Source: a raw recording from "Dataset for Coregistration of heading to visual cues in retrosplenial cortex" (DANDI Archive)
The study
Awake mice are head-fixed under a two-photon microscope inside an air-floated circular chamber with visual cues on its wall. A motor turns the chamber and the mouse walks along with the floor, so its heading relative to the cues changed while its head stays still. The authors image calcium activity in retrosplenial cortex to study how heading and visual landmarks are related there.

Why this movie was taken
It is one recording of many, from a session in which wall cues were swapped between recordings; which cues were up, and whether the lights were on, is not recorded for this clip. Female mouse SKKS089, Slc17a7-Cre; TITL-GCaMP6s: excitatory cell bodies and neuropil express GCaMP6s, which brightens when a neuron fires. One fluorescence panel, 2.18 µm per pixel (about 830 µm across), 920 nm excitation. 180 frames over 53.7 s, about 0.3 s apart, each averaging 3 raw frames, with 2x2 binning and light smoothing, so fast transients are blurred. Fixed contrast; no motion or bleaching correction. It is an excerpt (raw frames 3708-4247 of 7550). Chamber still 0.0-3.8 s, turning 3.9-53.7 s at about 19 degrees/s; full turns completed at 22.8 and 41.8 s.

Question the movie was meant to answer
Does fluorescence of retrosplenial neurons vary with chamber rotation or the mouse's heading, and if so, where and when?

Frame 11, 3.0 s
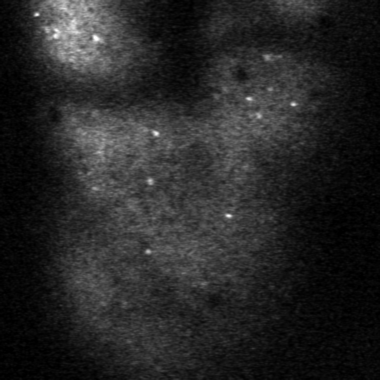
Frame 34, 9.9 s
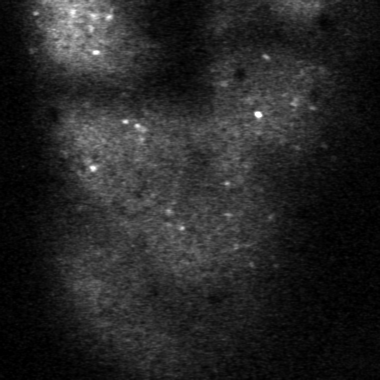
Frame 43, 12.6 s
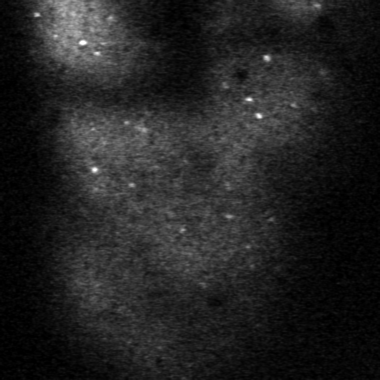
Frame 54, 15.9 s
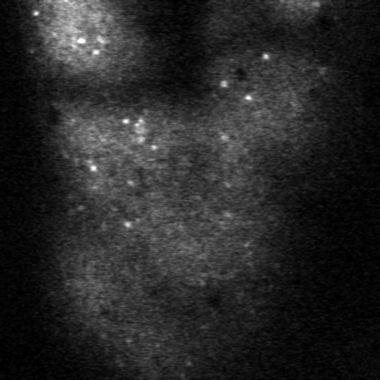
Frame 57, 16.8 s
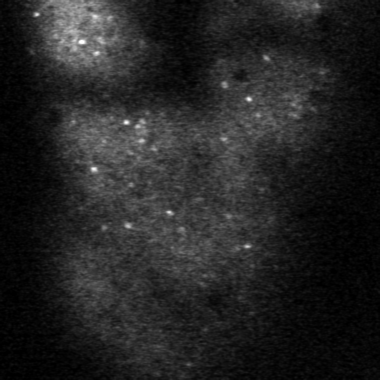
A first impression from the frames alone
A trio active at rest reappears together during the second turn, at an unrelated heading. With the chamber still, and just after turning began (about 1.5-4.5 s), these three cells stood out together in the central cortex. At 33.6 s three bright spots occupy the same relative positions, within a few µm, and little else is active there. The first is already visible at 32.1 s. Heading at 33.6 s differs from the starting heading by roughly 200°, so heading does not explain the match. Both episodes fall in quiet, low-neuropil periods with few active cells. My guess is that the trio marks a behavioural state such as standing or low arousal, or an internally generated assembly that returns whatever the chamber does. The deep member also fires at many other times, so the link rests mainly on the other two. A return to a similar focal plane could also produce it.

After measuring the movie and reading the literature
Three neurons light up together twice, perhaps by chance
In one 54-second clip from one mouse, the same three retrosplenial neurons were bright together twice (once beginning while the chamber was still, once half a minute later at another heading), but a fourth early partner did not return and two occurrences are too few to tell a functional group from coincidence.

Missing first: the decisive test, the trio fixed in advance over the full 7,550-frame recording with running, pupil and depth, cannot be run here, and the same cells could not be matched in the animal's other two movies.

What is seen is sound. Three spots with the stated spacing brighten together at 2.1-6.0 s and 32.4-34.8 s, well above noise, with centres agreeing within 1.5 µm. That is 2 clear joint episodes in 1 clip of 1 mouse. A fourth cell, as clearly part of the first episode, was silent in the second, so 3 of 4 returned. The chamber was still at the start of the first episode and turning in the second; headings differed by about 147°. Heading is an unlikely cause: other passes through the same directions gave nothing, except a weak bump at 21.3-22.5 s that did not recur at 41.8 s.

What it means is untested. The trio was chosen because it returned, and its third member is active for half of the last 150 frames. The argument rests on two cells with one clear late event each. They overlap by three frames or more in 12% of shifts and as long as observed in 4%; some trio of the five central rest-active cells overlaps in 19%. Recurring central trios, 73, lie within the shuffled 20-118, and sparse rest-active cells return together no more than chance (p = 0.11). Other measurements lean towards real coupling: with often-active cells included, trios return 70 times against 47.5 (p = 0.01), the two active sets share 7 ROIs against 2.4 expected, and the pair's late correlation is 0.70. One of 5 other movies, from another animal, also shows excess joint return of sparse rest-active cells, 2 of 5 by a looser limit, with a falling tail that could contribute. Neither other movie of this animal does.

The proposed quiet, low-neuropil state is poorly supported: neuropil in the first episode was above the clip's median, and steadiness and neuropil like the joint frames' hold for 162 of 180 frames, 23 of them joint. Running is unmeasured, so a behavioural state remains open. A focal shift is unlikely because the fourth cell stayed dark and structural similarity at 32.4 s is ordinary. Frame averaging cannot make such events, but the short excerpt can make a common coincidence look special.

The nearest paper opened, on visual cortex ensembles, already reports recurring spontaneous groups with many repeats; rest-favouring retrosplenial cells are known too. The source passages seen do not mention such a group. I judge chance about 50%, loose coupling 30%, behavioural state 12%.

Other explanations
1. Loosely coupled cells sharing an input, independent of heading (about 30%; inferred). For: the measurements listed against chance, and excess joint return in another animal's movie. Against: c4 drops out, c3 is uncorrelated with c1 and c2 over the clip (r = -0.09, -0.21), 2 clear episodes only, no excess in either other movie of this animal.
2. Behavioural state such as standing or low arousal (about 12%). Against: image steadiness and neuropil no worse than in the joint frames hold for 162 of 180 frames, of which 23 are joint, so those two proxies do not single the state out; c1 and c2 are silent at 40-50 s in equally steady, dim periods. Neuropil in episode 1 was not low. For: the joint frames' median motion, 0.19, is below the clip's 0.28 px per frame; rest-of-field similarity rises weakly to 0.21 and 0.10 at 30.6 and 32.4 s. Running is untested.
3. Return of focal plane (about 5%). For: structural similarity 0.69, 0.68 at 28.8-30.6 s is among the highest later values. Against: 0.65 at 32.4 s is ordinary, c4 stayed dark and the cells rise over seconds. A proxy only.
4. Heading or cue response (about 3%). For: weak bump at about 42-69°. Against: no response at 41.8 s, nor at the other passes through the second episode's headings.
5. Different cells at the two times: disfavoured; centroids agree.

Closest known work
Nearest: PMC8376248 (opened, passages): awake mouse visual cortex, spontaneous ensembles recur within and across days above shuffle, with locomotion correlation examined. Same: the same excitatory cells coactive again without a driving stimulus. Differs: visual cortex, population statistics, many repeats. Left as new: only that one retrosplenial trio did this twice during imposed rotation, which is not statistically secure.
PMC7438634 (opened, passages): retrosplenial CaMKII neurons in darkness; 17.1% negatively and 25.9% positively correlated with run speed. Same: rest-favouring retrosplenial cells would be ordinary. Differs: running measured, no trio.
PMC5557927 (opened, passages): retrosplenial sequences locked to location during movement, not stillness. Differs: position-locked.
PMC6013279 (abstract only): retrosplenial memory ensembles; the summary presents reactivation at retrieval as presumed. Different timescale and method.

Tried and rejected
Mistaken identity: rejected. Circular shifts of pair, trio and any choice of trio. Population-vector similarity and sliding overlap: the 31.8 s window shares most sparse cells, 3 of 9, two being c1 and c2. Structural depth proxy. Quiet-state proxies. Cell matching to the same animal's movies failed. Rest-group return elsewhere: I first put the excess in two movies down to the tail of the first episode; with a 15 s cut it persists in one with sparse cells and in two with the looser limit, so that dismissal is withdrawn. Artefact check: a single panel of linear averages over 3 raw frames and 2x2 pixels cannot create events lasting seconds in three cells and not in c4; averaging blurs onset order, so the sub-second lags are not interpreted. The excerpt hides how often the trio meets or fails to meet in the other 7,010 raw frames, and could make a common coincidence look special.

